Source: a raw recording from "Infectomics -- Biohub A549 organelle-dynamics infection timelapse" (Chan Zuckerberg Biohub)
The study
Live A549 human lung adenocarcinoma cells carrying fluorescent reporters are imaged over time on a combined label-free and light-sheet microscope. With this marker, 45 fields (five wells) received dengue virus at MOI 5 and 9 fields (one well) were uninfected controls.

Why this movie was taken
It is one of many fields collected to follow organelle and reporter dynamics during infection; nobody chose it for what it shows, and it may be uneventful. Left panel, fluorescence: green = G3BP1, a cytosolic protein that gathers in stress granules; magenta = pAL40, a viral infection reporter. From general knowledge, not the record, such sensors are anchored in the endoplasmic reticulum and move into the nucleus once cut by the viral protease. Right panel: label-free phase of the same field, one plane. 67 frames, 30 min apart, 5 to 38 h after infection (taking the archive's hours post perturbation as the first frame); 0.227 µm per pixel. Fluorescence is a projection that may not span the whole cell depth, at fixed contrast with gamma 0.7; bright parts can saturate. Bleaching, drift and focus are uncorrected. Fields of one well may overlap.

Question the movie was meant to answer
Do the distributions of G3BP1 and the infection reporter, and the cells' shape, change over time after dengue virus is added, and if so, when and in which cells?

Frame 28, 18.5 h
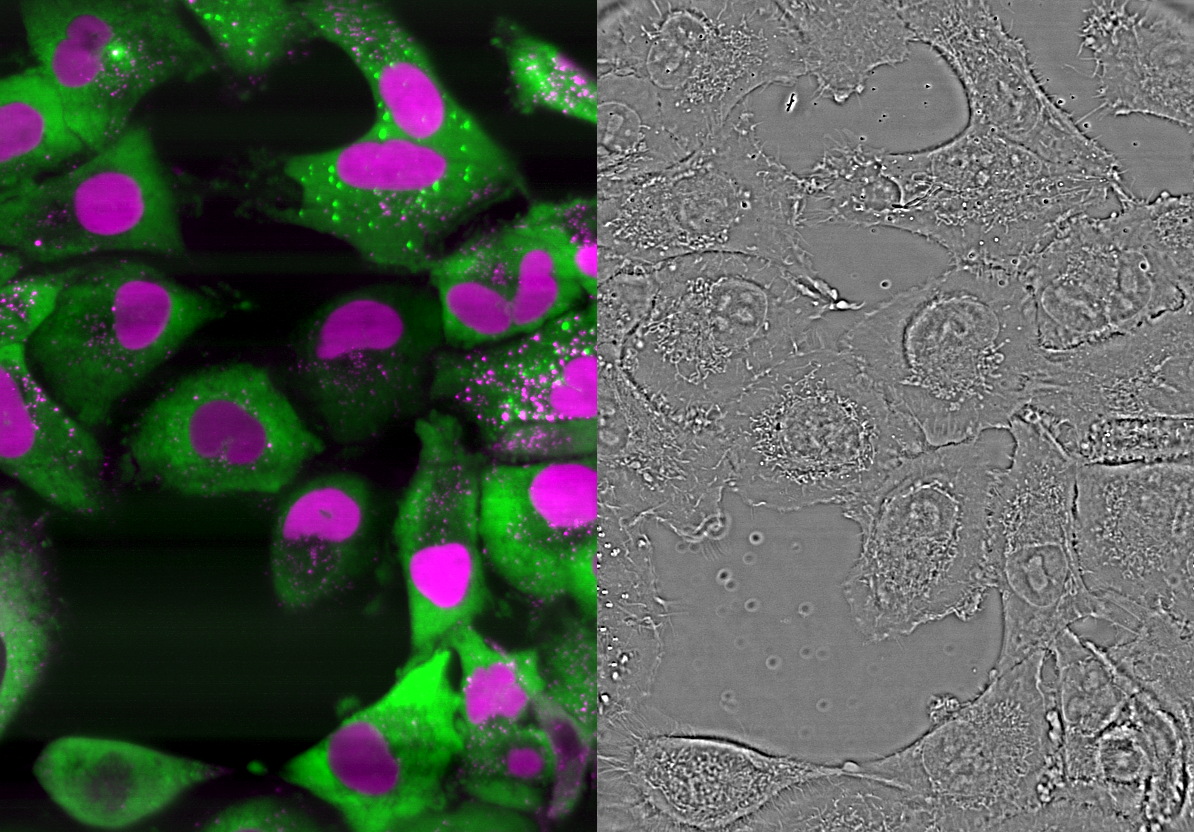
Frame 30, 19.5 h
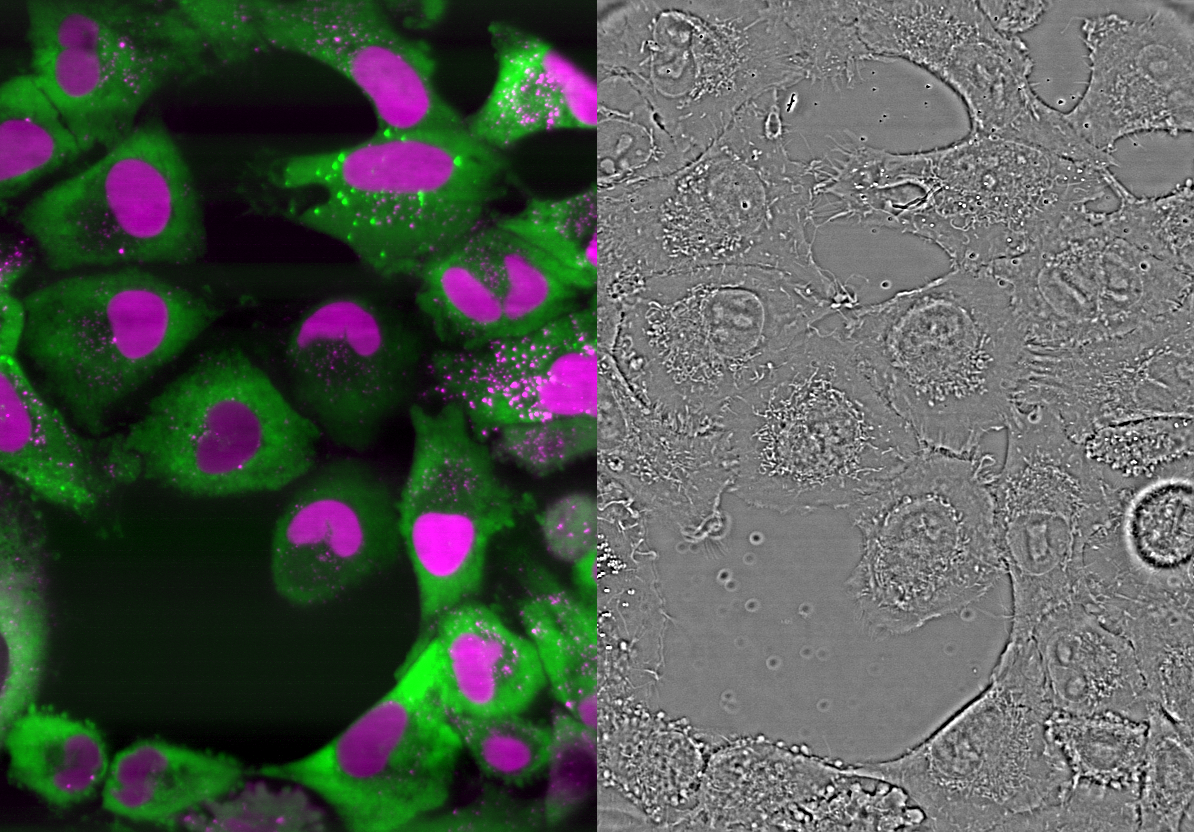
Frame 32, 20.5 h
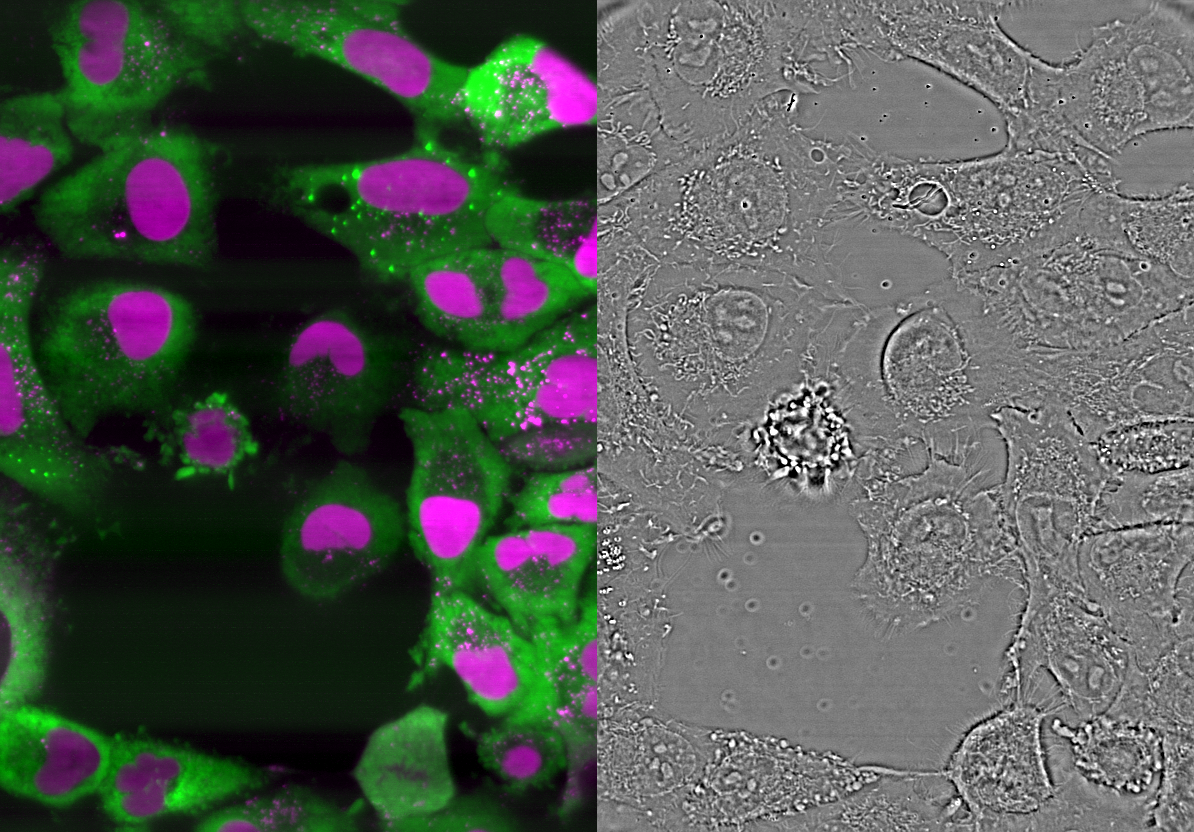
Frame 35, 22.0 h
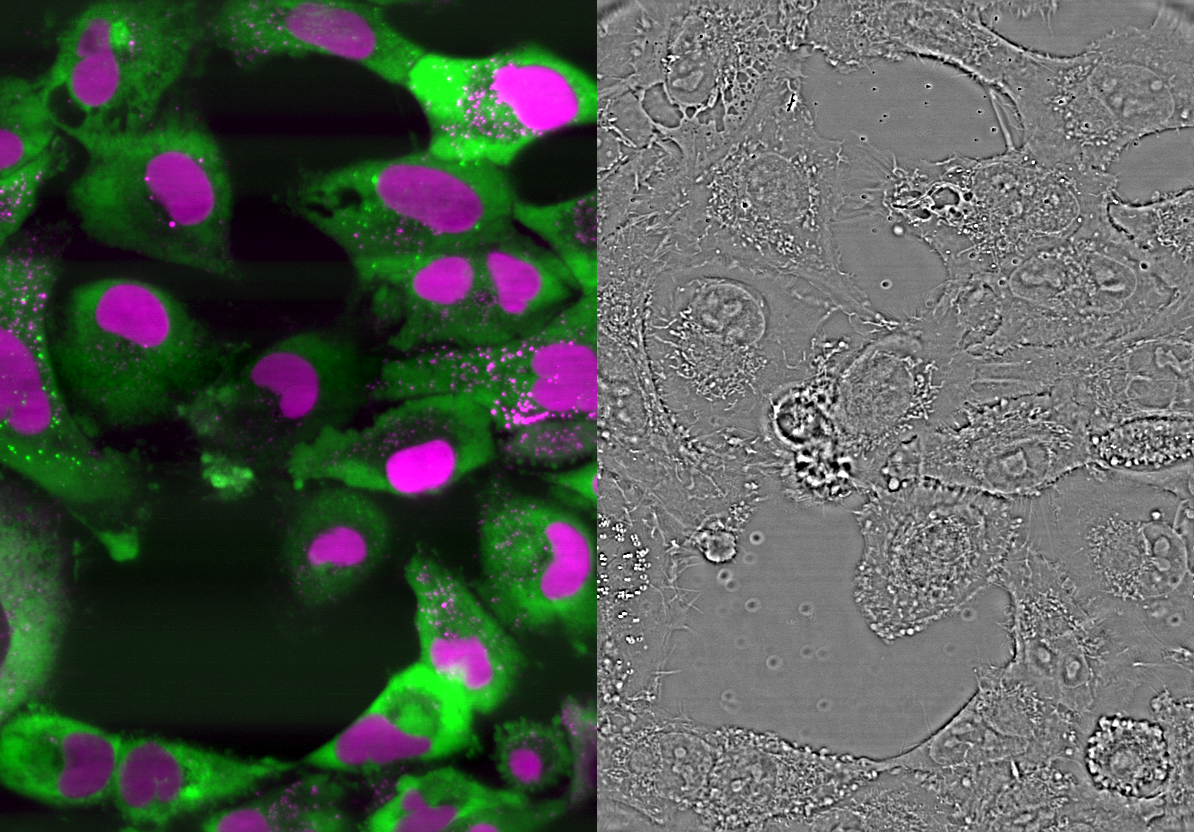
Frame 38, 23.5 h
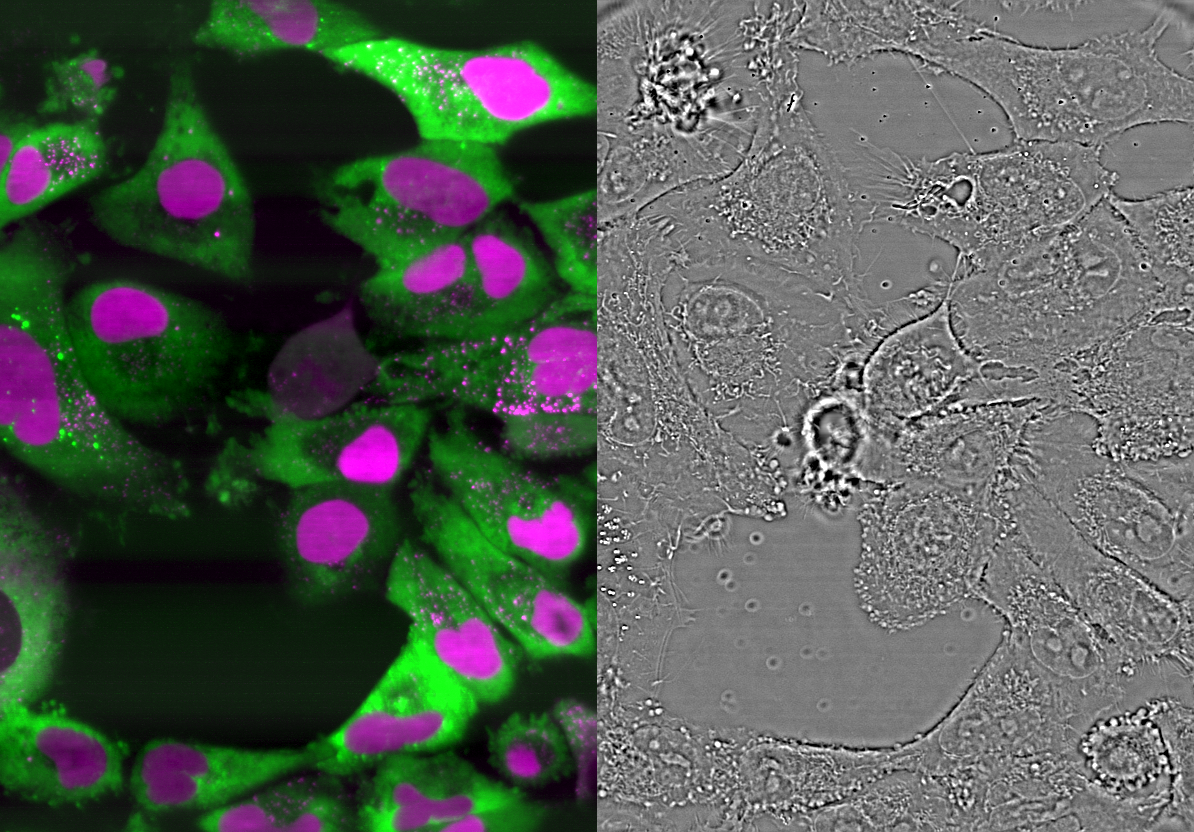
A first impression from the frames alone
Long-lived granule-bearing survivors have large nuclei with weak or fading pAL40. Seen: the spindle cell's nucleus is among the brightest at 13-18 h but is far dimmer and broader by 38 h, while the adjacent binucleate cell stays brighter. The lower partner's nucleus also enlarges and dims as its G3BP1 foci recur, and the left-edge cell keeps foci beside a large, moderate nucleus. All three survive to 38 h. Inference: repeated translation arrest could limit viral protease and reporter synthesis, so these cells may be partly restraining infection. Nuclear swelling that dilutes a fixed reporter pool is a strong alternative. The indented-nucleus cell was weak from the start and died, so this is not a simple protective rule.

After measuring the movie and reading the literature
Infection reporter fades with or without G3BP1 spots
The infection reporter faded late in 52 of 54 tracked infected nuclei, including three large ones in cells with G3BP1 spots, and across the whole set fading did not depend on spots; among the few large nuclei a link with spots is hinted at but not settled.

First, what is missing: nothing here measures viral RNA, translation or reporter turnover, so restraint of virus cannot be tested. What can be tested is whether foci-bearing cells lose nuclear reporter differently. Overall they do not; among large nuclei the answer is unsettled.

Dengue-infected A549 cells carry a reporter that enters the nucleus as infection proceeds. The first reader saw three long-lived cells with G3BP1 foci ending with large, weakly labelled nuclei.

The fading is real in one of the three cells and partly in another. In the former spindle cell the nuclear mean falls from 0.68 to 0.17 and integrated signal from 2695 to 802 with 15% more area, so swelling cannot explain it. The lower partner fades too, but its enlargement is mostly re-expansion after compaction, and sustained foci came after its peak. The left-edge cell is large and moderate and hardly fades.

Fading is also common. In four infected wells 52 of 54 late tracks dim: 11 of 12 with few foci and 21 of 21 with many, at -0.052 and -0.051 per hour. Controlling for peak time and nuclear area leaves no significant link (partial rho -0.06, p 0.68), nor does an earlier window show one (57 tracks, p 0.63). The spindle cell had 12 or more foci in every tracked frame from frame 10, while its reporter was at its brightest.

Several measurements went the other way. A coarser first test gave rho -0.34, p 0.014. In nuclei above 3000 px, five many-foci tracks faded faster than six with fewer (p 0.030), but not significantly at three other cut-offs or in integrated signal. One of the five was partly saturated. The spindle cell's early fall is the second steepest of 57, at a stage when only half the tracks were falling. A size-dependent effect therefore stays open. The binucleate neighbour is not a clean granule-free contrast.

Could the images have made this? Simple bleaching is unlikely, because control magenta does not fall late, but bleaching of an unreplenished pool is possible. The field jump does not match the onset. Spindle's green ring stays level while magenta falls, arguing against focus. Projected integrals are not true mass.

The best explanation is late loss of host-expressed reporter in surviving infected cells. Dengue's repression of host translation is published (PMC5225315), and an A549 Zika sensor paper already says the nuclear signal may weaken after conversion (PMC5850402). The mechanism here is inferred. A crude survival comparison showed no clear foci effect (18 of 35 few, 21 of 36 many).

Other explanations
1. Granules or translation arrest restrain viral protease and reporter synthesis; about 15%. For: items (a)-(d) above. Against: spindle had 12 or more foci in every tracked frame from frame 10, while its reporter was already 0.65-0.69 and peaked about frame 21; lower partner passed its peak before sustained foci; left-edge cell, among the richest in foci, fades slowly (-0.025 per h; 40 of 54 tracks fall faster). Low cleaved reporter after conversion need not mean low virus.
2. Dilution by swelling: rejected for spindle; minor in lower partner. Integrals in a projection are not true mass: lower partner's integral dips and recovers with area.
3. Bleaching, focus or field jump: the jump does not coincide with onset. Control foreground magenta at frames 40, 50, 60, 67 was 0.070, 0.098, 0.110, 0.098, against 0.106, 0.097, 0.075, 0.061 here. In spindle, ring green stays 0.228 to 0.240 while ring magenta falls, so defocus or a narrowed projection is unlikely for that cell. Cell-specific bleaching of a pool no longer replenished is not excluded: control cells keep making reporter.
4. Large cells show more countable foci: rho 0.25, p 0.064.
5. Survival linked to granules: crude test only. Tracks kept to frame 64 or later: 18 of 35 with few foci, 16 of 26 middle, 21 of 36 many; no clear difference, and lost tracks are not all deaths.

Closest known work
Nearest, PMC5850402 (opened at passages): Zika NLS-GFP protease reporter in A549. Same: infected cells can be followed 'even if the nuclear signal subsequently weakens because of decreased expression or stability'; a very small percentage of converted cells survived imaging. Differs: Zika (sensor not activated by DENV-2), no G3BP1; fading not quantified in the passages read. Left as new: only the numbers for dengue, and the comparison with foci, which is null overall.
PMC9640912 (opened at passages): ER-anchored DENV protease reporter; nuclear entry from about 8 h, rising through a 20-h movie in U2OS. Same principle; differs in no late phase and no granules.
PMC5225315 (opened at passages): dengue progressively represses host translation to 48 h (Huh7; polysome repression also in A549), with viral protein synthesis efficient and stress granules suppressed. Offers a granule-independent cause; differs in fixed/bulk readouts, and these cells do show G3BP1 foci.
PMC8857493 (not opened; abstract opening only): flavivirus-induced stress-granule disassembly.

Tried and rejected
Needed but impossible here: viral RNA, puromycin, PKR loss, reporter mRNA or half-life, raw 3D stacks. First tracking broke at frames 40-41 (field shift), corrected. Split large nuclei gave false small late areas for spindle; merging relaxed and rerun. The first foci counter had high background; its weak positive link was followed by a stricter counter and log-slope over frames 46-67, null overall. Counter and outcome measure both changed, so the first result is not strictly overturned. 57 late tracks became 54 after dropping slopes steeper than -0.15 per h or very dim starts; all 57 give rho 0.02. Tracks had to reach frame 64, so the sample is of survivors, and the two nuclei of one cell count separately. Control bleaching was judged on the field, not per nucleus. The bright neighbour (track 69) was 80% saturated, making its early fade underestimated and its late slope unreliable; it is one of the five large many-foci tracks. Foci are 2D counts near each nucleus, so neighbours can contaminate. Well B3 and three other controls were not opened. My first draft called the binucleate neighbour granule-poor; its foci counts do not support that.

